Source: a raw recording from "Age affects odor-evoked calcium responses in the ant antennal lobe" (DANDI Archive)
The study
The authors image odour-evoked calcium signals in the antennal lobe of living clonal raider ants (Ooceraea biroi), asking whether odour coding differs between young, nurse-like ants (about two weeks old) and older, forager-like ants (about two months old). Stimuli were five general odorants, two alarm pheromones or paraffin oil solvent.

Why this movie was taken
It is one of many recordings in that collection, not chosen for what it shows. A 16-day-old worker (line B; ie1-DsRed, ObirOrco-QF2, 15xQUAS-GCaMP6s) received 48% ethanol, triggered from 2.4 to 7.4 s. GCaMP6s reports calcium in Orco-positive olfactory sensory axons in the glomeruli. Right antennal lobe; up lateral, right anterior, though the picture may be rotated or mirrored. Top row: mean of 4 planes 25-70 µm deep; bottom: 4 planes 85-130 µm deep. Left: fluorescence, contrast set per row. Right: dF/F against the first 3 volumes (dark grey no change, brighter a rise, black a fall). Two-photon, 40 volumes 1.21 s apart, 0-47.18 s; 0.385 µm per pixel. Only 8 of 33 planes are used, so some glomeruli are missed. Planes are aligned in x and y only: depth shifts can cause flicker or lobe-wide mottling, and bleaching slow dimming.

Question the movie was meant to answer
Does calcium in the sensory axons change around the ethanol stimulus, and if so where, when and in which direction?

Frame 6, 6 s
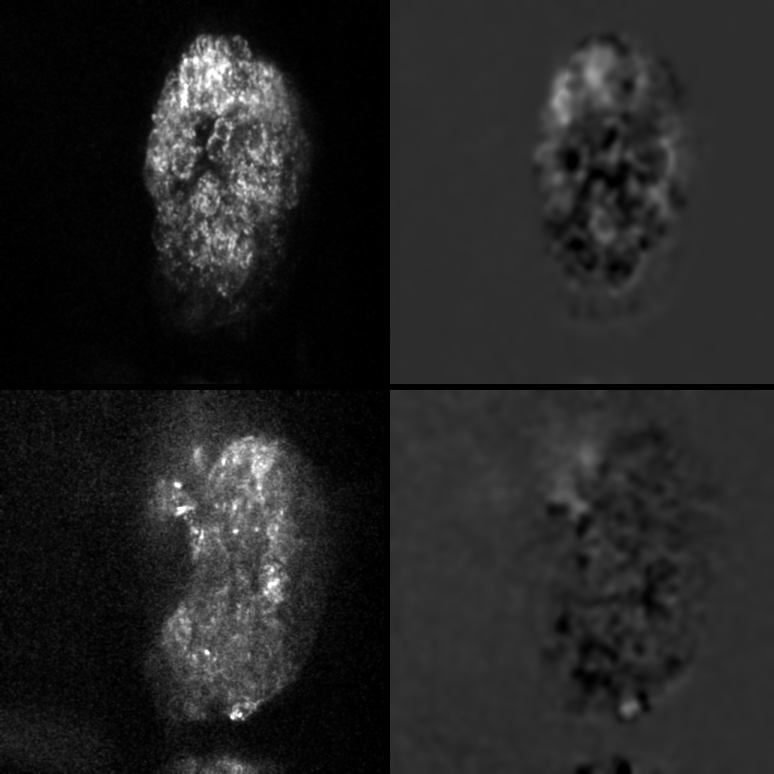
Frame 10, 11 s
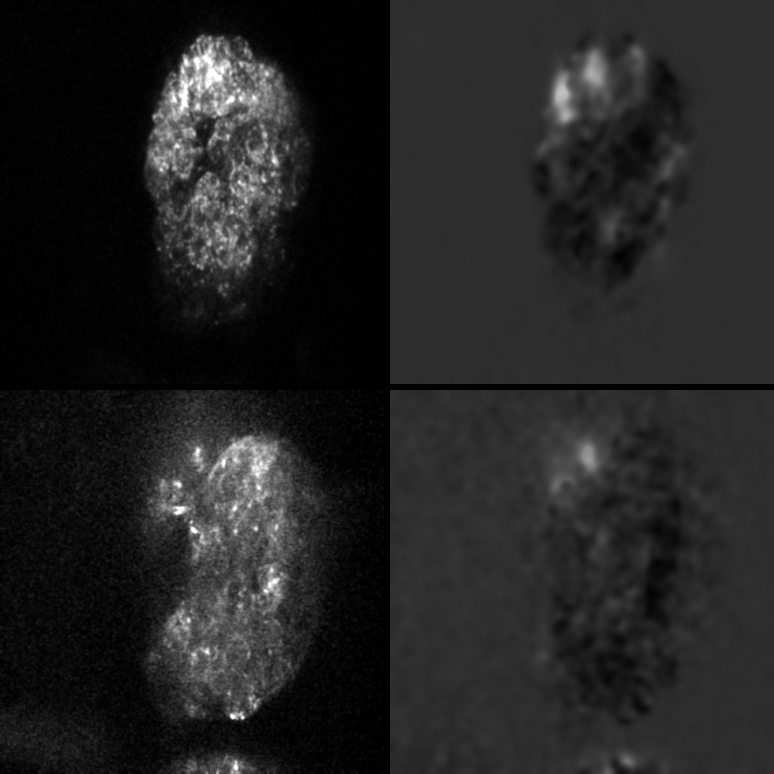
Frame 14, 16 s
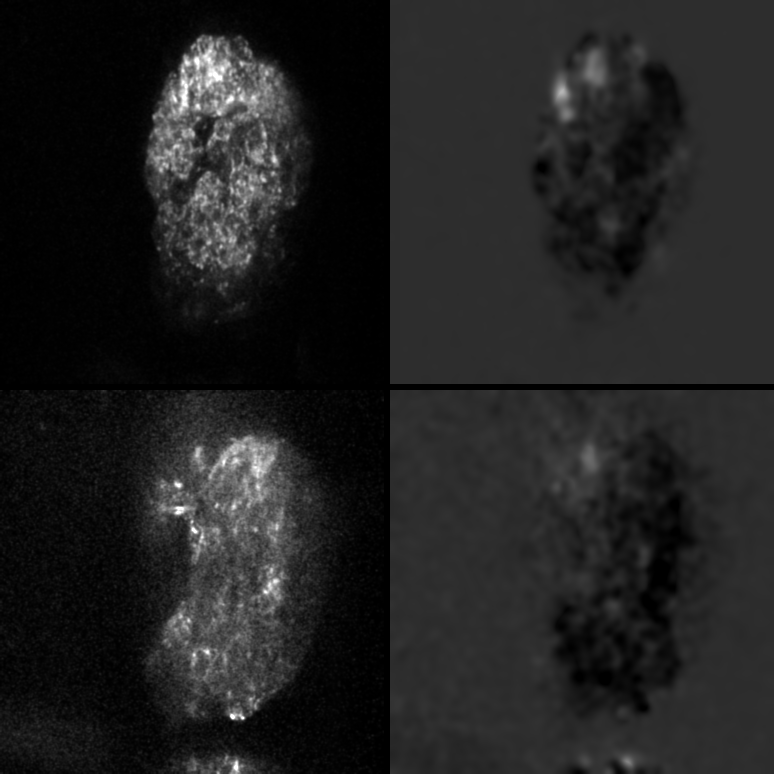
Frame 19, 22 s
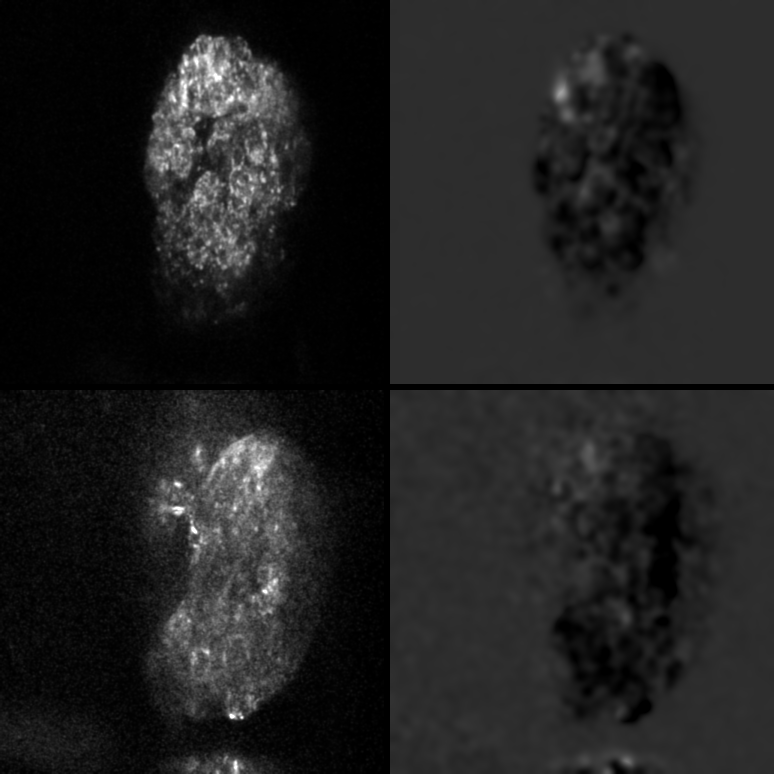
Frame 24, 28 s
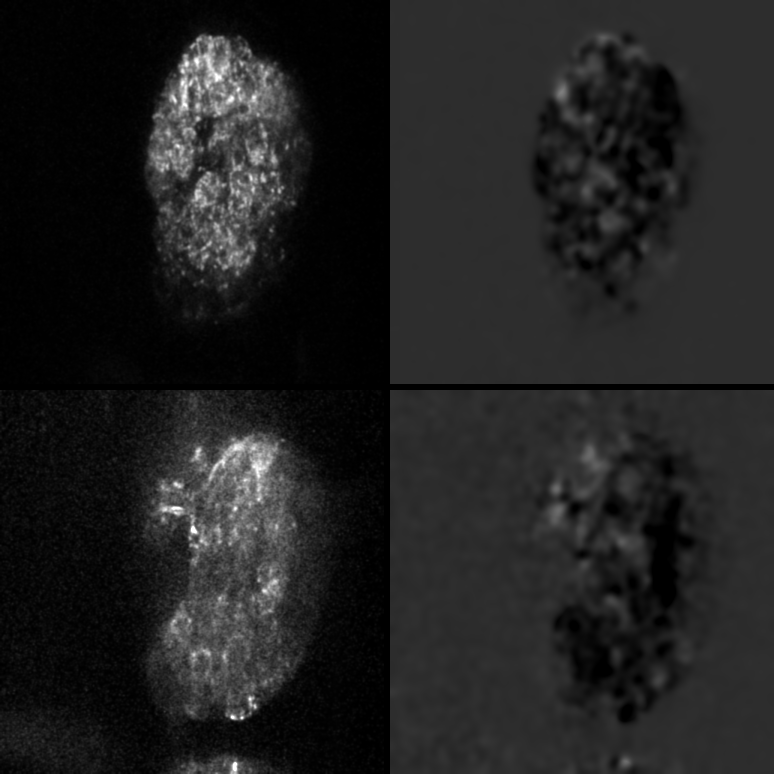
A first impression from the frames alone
Neighbouring ethanol-driven sensory terminals lose calcium at very different rates, and one pauses at about half its peak. Seen in frames and notes: the two main foci reach similar peaks, but the neighbour falls steadily to near baseline by 28 s. The posterior focus holds at about half its peak from 17 to 23 s and keeps about a third at 28 s. The anterior focus, the weakest, disappears first. Notes: a repeat ethanol trial on this ant shows the same difference and a similar pause. Established: GCaMP6s decay of one to a few seconds is too short for this tail. Inference: the receptor neurons feeding the posterior focus may still detect residual vapour, adapt slowly, or gain calcium from stores; presynaptic inhibition may shorten the neighbour's response. Because loss roughly follows peak strength, a simpler reading is one fading vapour pulse read at different sensitivities. The pause fits that less well, but it overlaps returning tissue movement. Different time courses could let the lobe carry time since odour as well as identity.

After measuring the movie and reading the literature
Ethanol spot's 'pause' is mostly brain movement
In one ant given ethanol twice, one spot in the smell centre seemed to pause as it faded, but much of that pause and about half or more of its long tail follow the brain shifting in depth, and at most a modestly slower fade than its neighbours remains.

What cannot be tested comes first: there is no full depth stack, vapour trace, concentration series or drug here, and foci could not be matched in 0 of 2 other ethanol ants. Everything below is one ant, two trials.

Ethanol raises calcium at the lateral end of the antennal lobe in 2 of 2 trials and paraffin does not in 1 of 1. The first reader saw one focus linger and pause. In raw traces that is true: the rim part of the posterior focus keeps .43 and .32 at 33-40 s, above the drift of non-responding patches, and stops falling between frames 15 and 20 while its neighbours fall. The lower part of the same focus, however, falls to .05 and -.05.

These panels average four planes aligned only in x and y, and subtract the first three volumes, so a depth shift can imitate a slow signal. I tested this with a depth index made from the medial lobe alone. Before the odour response, the rim focus already follows the index in 2 of 2 trials (slopes .28 and .16), while the other three foci do not. Removing that slope halves the late tail in the main movie and cuts it by two thirds in the repeat. Taking the slope from one trial and applying it to the other turns the pause into a fall in 2 of 2. The pause is therefore mostly movement.

Several results go against a pure artefact. In the main movie the trace stays .04-.08 above a smooth decay at frames 18-20, up to about two noise units. After correction the rim focus is slower than the part below it in 4 of 4 fits, about 14-15 s against 10-12 s, and slower than the neighbour in 3 of 4. Without depth correction and with a free end level it is slowest in 0 of 2 trials, so the ranking depends on the correction. The pre-stimulus slope rests on eight frames and the control's slope is inconclusive. The anterior focus's early loss depends on the baseline model: 9-10 s or 4-5 s.

All main foci fade more slowly than GCaMP6s alone (established knowledge). Lingering ethanol, slow receptors, stores and inhibition are untested.

The source paper reports one slower decline, for 3-hexanone in older ants. The nearest paper opened already shows glomerular differences in time course, some prolonged, in another ant; fly sensory neurons show the same. What is left is a modest possible difference in one ant, and a caution: decay comparisons in these four-plane averages need depth correction first.

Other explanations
1. Modestly slower offset at the rim focus (about 1.1-1.5 times post_lo; 0.9-1.3 times mid): 35%. For: 4 of 4 corrected fits against post_lo, 3 of 4 against mid. Against: one ant; uncorrected free-offset fits put it slowest in 0 of 2 trials; edge location.

2. One lingering vapour pulse read at different sensitivities: compatible with shared slow decay and the longest tail at the strongest focus; about 15% as the cause of any true difference (overlaps 1). Needs a vapour measurement and a concentration series; neither can be done here (each ant received one concentration).

3. Presynaptic inhibition shortening the neighbour: under 5%; no test possible here.

4. Store-derived true plateau: under 5%; main residual of up to about 2 rms is all that is left, and it is not consistent in the repeat.

5. Display clipping: at most 0.5% of post_up pixels, 5% (main) and 19% (repeat) of mid. It lowers mid's peak and makes mid look slower, so it cannot create the reported contrast, but weakens mid's tau in the repeat.

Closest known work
Nearest: PMC2841603 (opened in part): Camponotus antennal lobe; glomerular time courses differ, many returning slowly over several seconds, some with a prolonged tonic component. Same kind of difference; it images projection neurons, 1 s pulses, other odours. What would be left as new is only a modest difference in ant sensory axons to ethanol, not established here.

PMC11265976 (opened): same dataset; slower decline with age for 3-hexanone in one glomerulus.

PMC5696509 (opened in part): fly sensory-neuron dynamics depend on the receptor and odorant combination.

PMC5960692 (opened in part): fly sensory axons include on, off and prolonged responses; PID-checked pulses; most example responses reach baseline within 20 s; patterns in axons poorly identify past odour.

PMC3499765 (opened in part): dynamics differ by receptor family. PMC4994068 (opened in part): sustained peripheral responses after strong pulses, sharpened by presynaptic GABA receptors. PMC4735300 (abstract only): prolonged tonic Or42b responses.

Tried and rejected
My first reading, that all foci decay alike, is narrowed: after depth correction post_up is slower than post_lo in 4 of 4 fits. xy drift as cause: at most 0.4 px (main) and 0.6 px (repeat). Rim brightening as the whole cause: a rim patch near (58,182) rises .12 in the main movie but falls .07 in the repeat. Lobe-median bleaching correction: local drift differs, so not used for rates. Duplicate frames: none. Dropping f15-16, when the repeat moved most, leaves the fitted depth slope at .23±.05 and .25±.06 and tau at 15.2 and 14.1 s, so the slope does not rest on those frames. Control depth slope: inconclusive. Matching foci in two other ethanol ants: failed. Depth registration across all 33 planes: cannot be run from these movies.

